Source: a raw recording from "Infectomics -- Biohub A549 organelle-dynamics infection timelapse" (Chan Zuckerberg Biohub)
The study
The archive collects long 3D timelapses of live A549 human lung adenocarcinoma cells carrying fluorescent reporters, uninfected or infected with a flavivirus, pairing fluorescence with label-free imaging to follow organelles during infection. With this marker, 16 fields were filmed with Zika virus and 4 uninfected.

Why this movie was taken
It is one field of the Zika well (MOI 5), not chosen for its content; fields of this well may overlap. Left: light-sheet fluorescence, green = TOMM20 (mitochondria; inferred, as the archive labels the wells G3BP1), magenta = pAL17, a viral infection reporter. From general knowledge, not the record, such sensors are anchored in the endoplasmic reticulum and move to the nucleus if viral protease cuts them. Right: label-free phase, one plane, same field. 67 frames, 30 min apart, 3 to 36 h after infection (virus addition is not filmed; the start time is taken from archive metadata); 0.227 µm per pixel. Fluorescence is a projection that may not span the whole cell depth, shown at gamma 0.7 with fixed contrast; bright parts can saturate. Bleaching, drift and focus are uncorrected.

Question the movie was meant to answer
Do the reporter's location and brightness, the mitochondria and the cells' shape or number change over this period, and if so when and in which cells?

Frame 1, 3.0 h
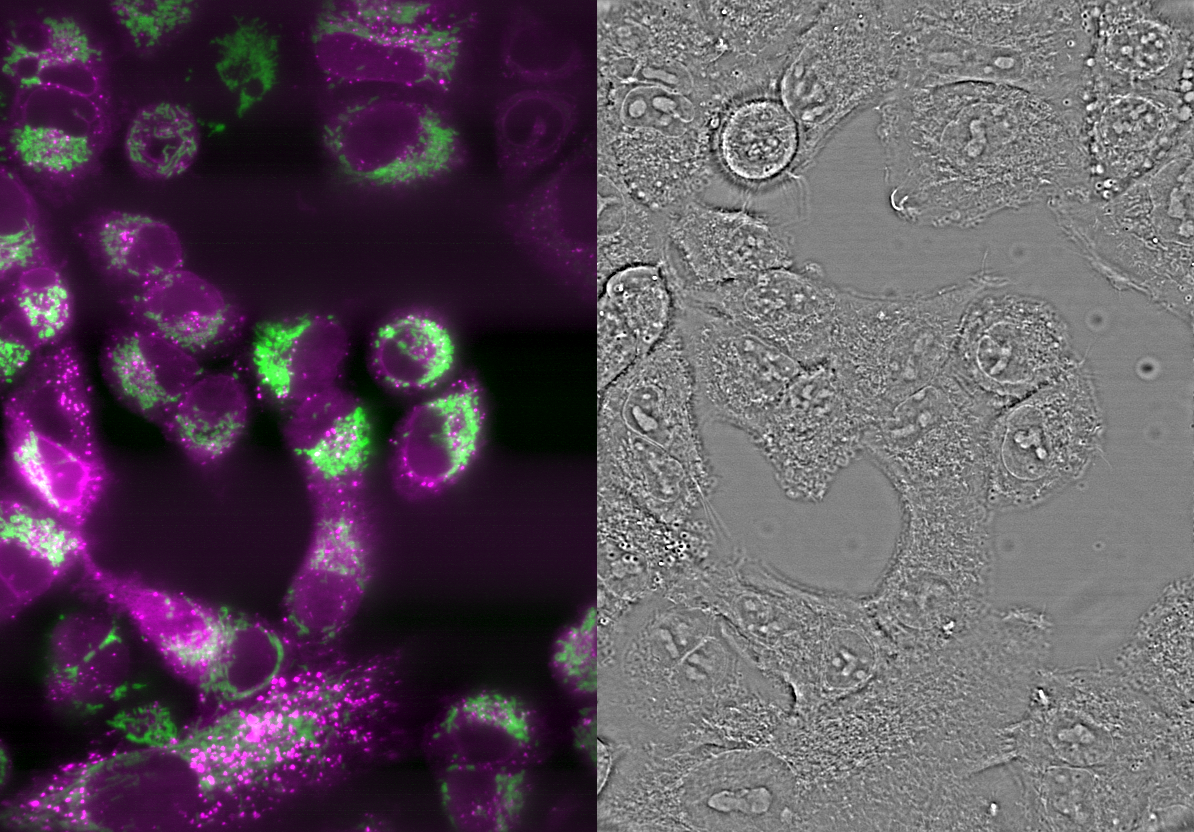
These are A549 lung epithelial cells, growing as a patchy sheet with open gaps, 3 h after Zika virus was added. TOMM20, an import receptor of the mitochondrial outer membrane, marks the mitochondria. pAL17 is probably tethered to the ER and released to the nucleus when the viral protease NS2B-NS3 cuts it. In other work, Zika's RNA is translated at the ER into a polyprotein that this protease helps process, and the virus then remodels ER membranes into replication sites. The movie asks when each cell crosses that threshold, and what happens to its mitochondria and shape.

Most cells look healthy: they are spread flat, with smooth nuclei and distinct nucleoli in phase. Their mitochondria form short tubules and grains, often massed on one side of the nucleus. One rounded cell near the top, with mitochondria scattered throughout, is probably in mitosis.

pAL17 is mostly a dim haze, with nuclear rims in some cells, as expected for uncut, ER-anchored reporter. The bright puncta, densest in the large spread cell at the bottom, may be lysosomes or reporter aggregates. One cell on the left has a bright nuclear region; so early, high expression or overlying ER is as plausible as cleavage. Expression varies widely, so each cell must be judged against its own baseline.

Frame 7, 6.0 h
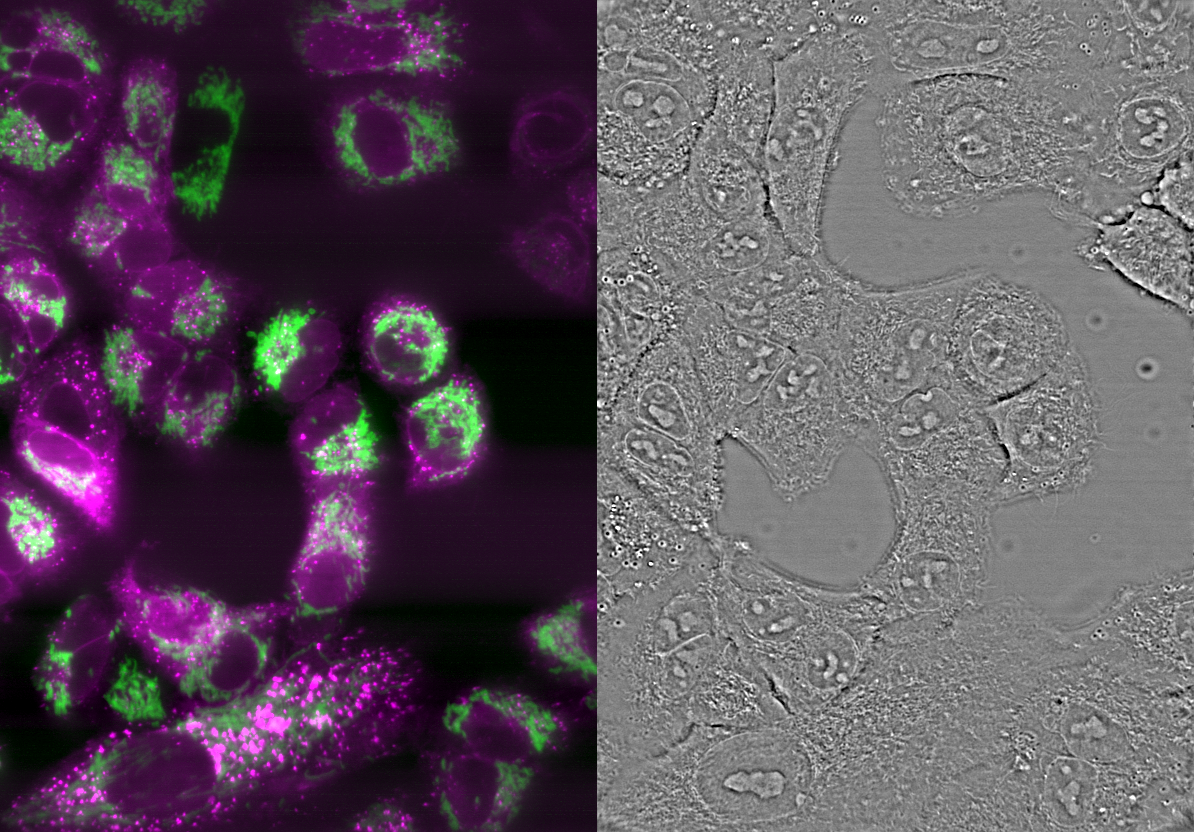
The culture is still growing and moving normally, with no clear sign yet of a reporter response to infection. The rounded cell near the top was indeed in mitosis: it splits by 4.0 h, and both daughters, each with a share of the mitochondria, have flattened into the sheet by 6.0 h. A second cell, at the right edge, rounds up by 5.0 h and is re-spreading at 6.0 h, probably after its own division.

pAL17 has not shifted to nuclei across the field. In the bright cell on the left, the rim around the nucleus now outshines its interior, favouring ER-held reporter over cleavage; its bright neighbour below has a filled nuclear region that stays ambiguous. In the large spread cell, puncta become coarser and cluster near the nucleus, perhaps through lysosome fusion or aggregation.

Mitochondria stay tubular, though one cell beside the gap spreads them from a crescent around its nucleus. A thin process between two cells stretches and is lost after 5.0 h, showing ordinary motility. Too little viral protease to detect is plausible this early.

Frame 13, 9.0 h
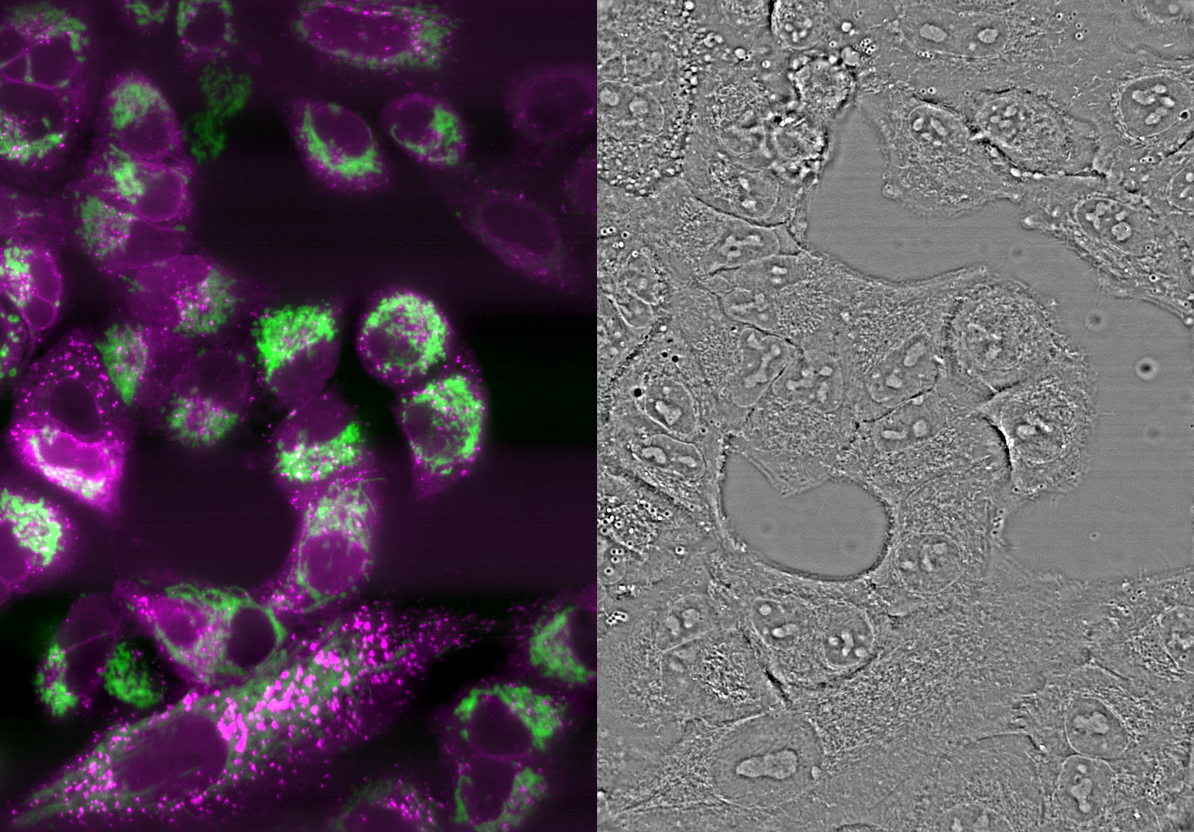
The sheet is still dividing, with three more cells passing through mitosis. Beside the upper gap, a flat cell with a ring of mitochondria rounds up at 7.0 h, elongates at 7.5 h and becomes two daughters by 8.0 h. By 9.0 h both have spread, with mitochondria back beside their nuclei, so mitosis still runs at an ordinary pace. A cell at the top edge is also rounded by 7.0 h, forms a pair by 8.0 h and is re-spreading by 9.0 h.

Across that gap, the cell with mitochondria but almost no visible pAL17 holds its shape until 8.0 h, contracts by 8.5 h and is two blebbing lobes at 9.0 h. Its TOMM20 signal dims and breaks up, probably because the cell lifts out of the imaged depth as it rounds. Blebbing of the cortex at cytokinesis fits the speed and the two lobes; apoptosis can also bleb, so its fate is not settled at this moment, and without visible reporter its infection status is unknown.

Elsewhere pAL17 shows no nuclear shift. The ambiguous nucleus below the bright cell fades, weakening the case for cleavage there. The large spread cell elongates, and its puncta disperse along it, so the earlier clustering was not lasting.

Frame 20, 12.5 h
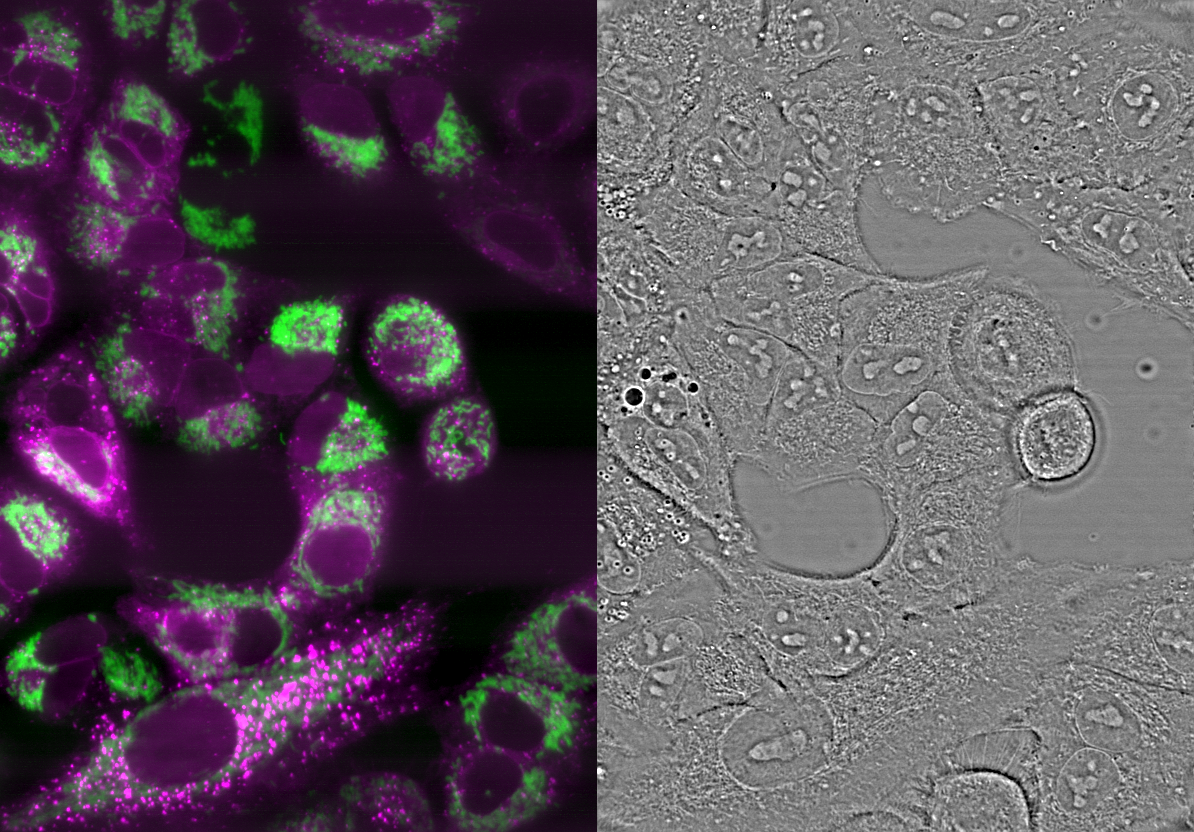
Division continues, and the reporter still shows no clear response. The blebbing, weakly reporter-expressing cell beside the upper gap completes mitosis: it resolves into two rounded daughters at 9.5 h that flatten by 10.0–10.5 h, each keeping a mitochondrial mass, so the blebbing was the cortical contraction of cytokinesis.

A cell at the right-hand gap edge narrows by 10.0 h, then rounds between 11.0 and 11.5 h, its mitochondria dispersing through the cytoplasm. It is still round and undivided at 12.5 h, so mitosis is likely but unproven. Another cell rounds at the bottom edge by 12.5 h.

No abrupt nuclear shift of pAL17 occurs; in the large spread cell, nuclear signal stays flat and well below that of the cytoplasm. The nucleus beside the lower gap looks more evenly filled, but it does not brighten, so overlying ER or focus explains this better than cleavage. In the large spread cell, coarse puncta give way to finer, scattered ones. Dark, round bodies enlarge near the bright cell on the left; they may be vacuoles or lipid droplets, with no established link to infection.

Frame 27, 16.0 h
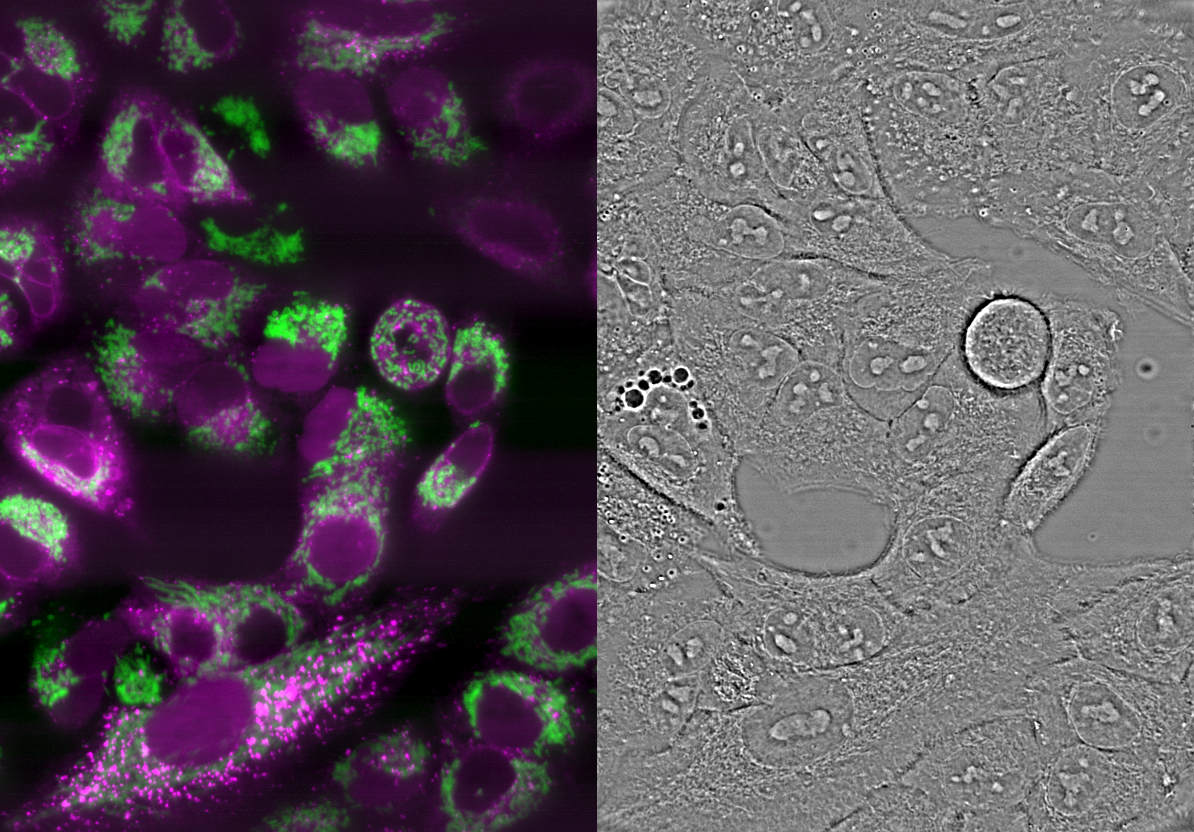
Mitosis continues at 16 h after infection, while several cells are starting to gain nuclear pAL17. The round cell at the right-hand gap edge was mitotic, as suspected: it pinches amid blebbing at 13.5 h, forms two daughters by 14.0 h, and these spread with mitochondria gathered beside their nuclei. It stayed round for roughly 2 h, longer than earlier divisions here, but one cell cannot tie that to virus. The bottom-edge cell blebs at 13.0 h and flattens by 13.5 h, consistent with division. The neighbour with a mitochondrial ring rounds by 16.0 h and loses its clear nuclear outline as mitochondria disperse, so it is probably entering mitosis.

In the large spread cell, nuclear pAL17 roughly doubles between 12.5 and 15–16 h while its cytoplasmic signal hardly changes, so the nucleus now matches the cytoplasm and its rim is less distinct. The upper nucleus of the close central pair rises more modestly, and nuclei beside the upper gap also look fuller. A nuclear gain without a cytoplasmic one fits early protease cleavage better than rising expression; overlying ER or focus could still contribute in the dimmer cells. Mitochondria remain tubular, and cells advance to narrow the upper gap.

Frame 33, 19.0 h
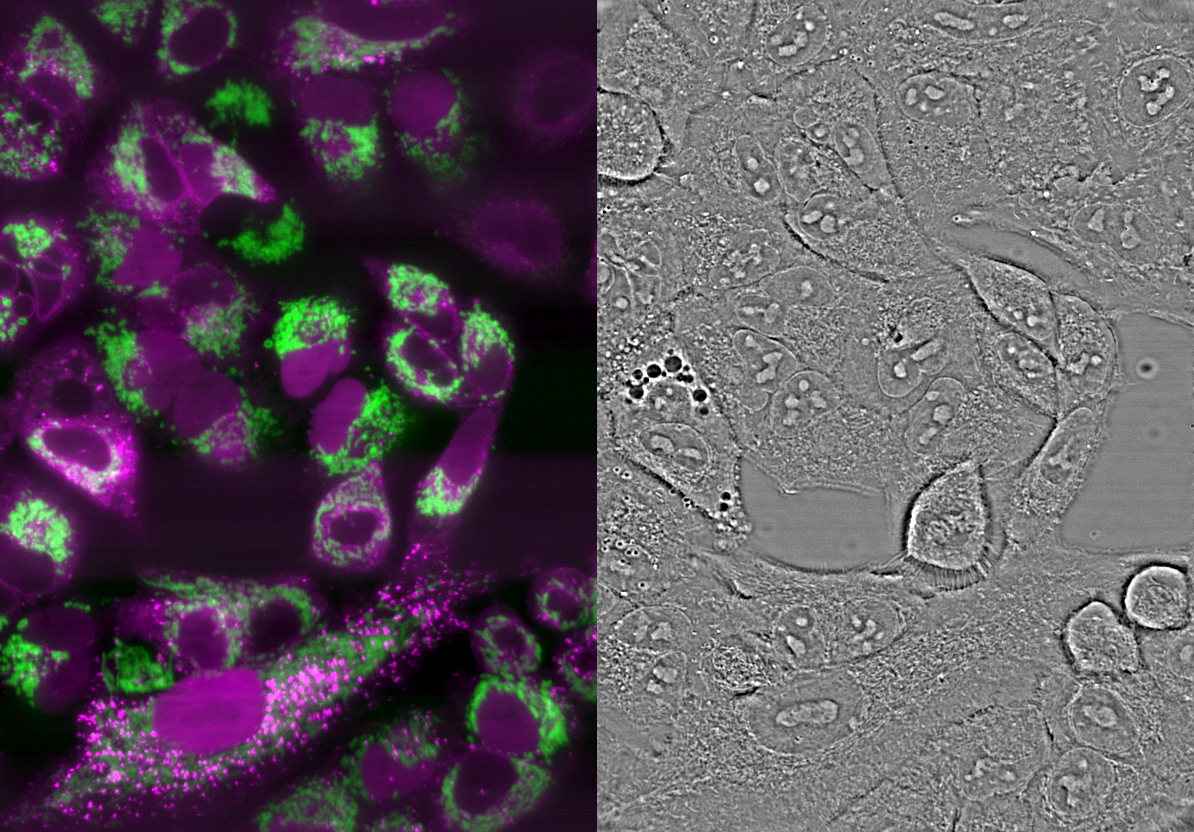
Some cells are probably starting to cleave pAL17, while others still divide at an ordinary pace. In the large spread cell, the nucleus brightens gradually and fills evenly by 19.0 h, while cytoplasmic puncta persist. Nuclei in the central cluster and in the elongated cell at the right-hand gap edge also outshine their surrounding cytoplasm. Slow nuclear build-up would fit a rising level of viral protease releasing ER-tethered reporter, though rising expression remains possible. The bright cell on the left keeps a darker nucleus inside bright cytoplasm, so the change is not field-wide.

The round cell divides amid blebbing by 17.0 h, and its daughters spread by 19.0 h. A right-edge cell rounds by 18.0 h and is a pair by 19.0 h, so the earlier 2 h rounding is not a trend. The cell beside the lower gap abruptly contracts at 19.0 h, leaving retraction fibres, and its nuclear pAL17 dims; envelope breakdown at mitotic entry could disperse it. Another cell rounds at the left edge. Mitochondria in spread cells remain tubular.

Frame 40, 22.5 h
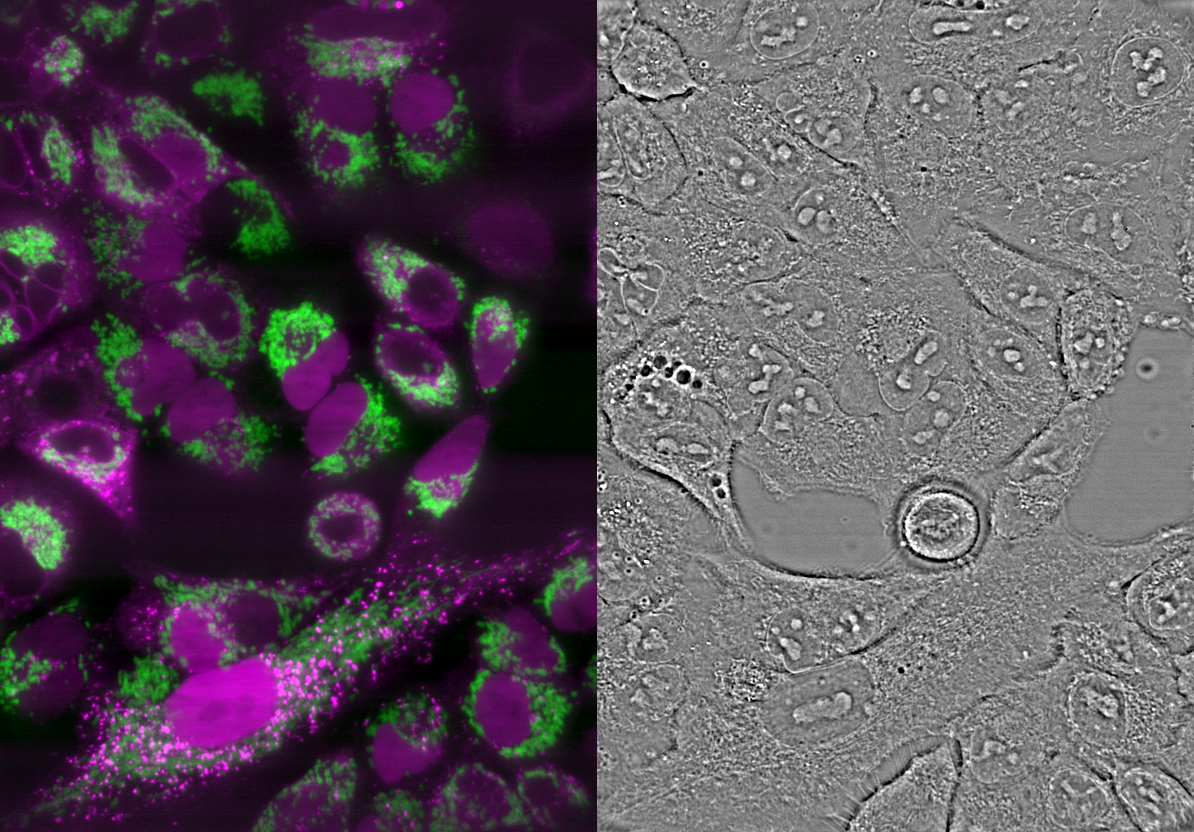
Probable pAL17 cleavage advances in some cells, and two of them begin to reorganise their mitochondria. In the large spread cell, the nucleus keeps brightening and its lead over the cytoplasm grows, as steady release by viral protease would predict; one nucleus in the neighbouring pair also brightens. In the left cell of the central cluster and the upper cell of the close central pair, both with filled nuclei, mitochondria draw around a round, mitochondria-poor zone beside the nucleus by 22.5 h. In other work in A549 cells, Zika replication vesicles gather into such a one-sided cluster [PMC13288479]; here that is only a possibility. The bright cell on the left still has reporter outside a dark nucleus, so timing or infection probably differs between cells.

The cell beside the lower gap is fully round by 19.5 h and still undivided at 22.5 h. A bar that excludes mitochondria and reporter crosses its centre, matching a granular band in phase, as aligned metaphase chromosomes would. At over 3 h this outlasts the other divisions seen here, suggesting delay in metaphase, though chromosomes are unlabelled and a viral cause is unproven. Meanwhile a left-edge cell divides by 20.5 h, the one above it rounds at 20.0 h and blebs at 20.5 h, probably dividing too, and a bottom cell pinches in two at 20.5 h.

At the right-hand gap edge, one cell contracts and blebs by 21.0–21.5 h but keeps its nucleus and mitochondria; stress is possible, but death is not established.

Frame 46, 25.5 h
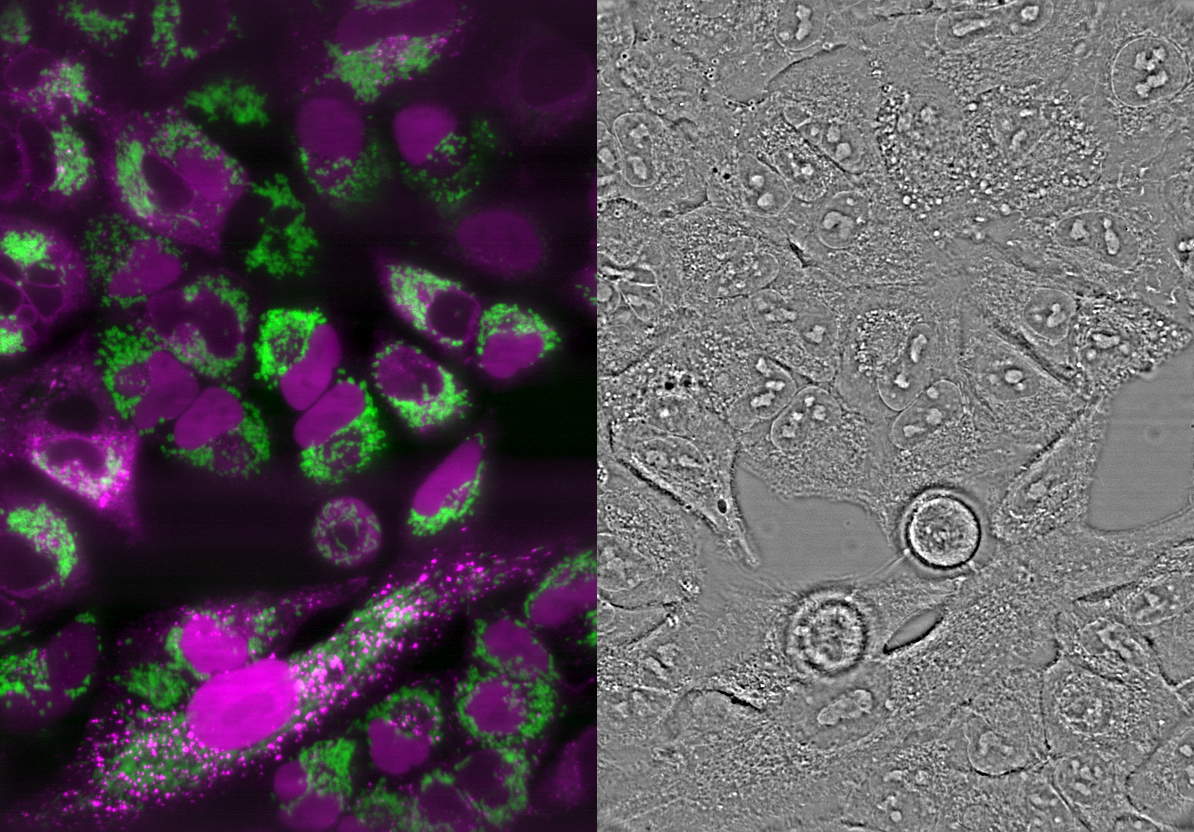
Probable protease activity keeps building in the large spread cell, whose nuclear pAL17 brightens steadily toward saturation while its cytoplasmic puncta persist. In the upper cell of the close central pair, mitochondria now form a clear ring round the mitochondria-poor zone beside its filled, notched nucleus, so this reorganisation is lasting. Beside the large cell, the edge of the neighbouring pair retracts by 23.5 h. One cell is round and blebbing at 24.0 h and still undivided at 25.5 h. The bright nucleus there stays compact and filled while the dimmer one disappears. Either the dimmer cell has entered mitosis and lifted away, or the bright one is contracting under stress.

The other round cell has now gone about 6 h without dividing, its mitochondria still ringing a dim centre that becomes less bar-like after 24 h. This strengthens the case for mitotic delay, though not for its cause. The contracted cell at the right-hand gap edge re-spreads, so its blebbing was not death, and a bottom cell rounds at 23.0 h and flattens by 23.5–24.5 h, consistent with division.

In two cells at the top, mitochondria become sparser around brighter-looking nuclei, and the cytoplasm turns granular by 25.5 h. This could be early cytopathic change, though a focus shift may contribute.

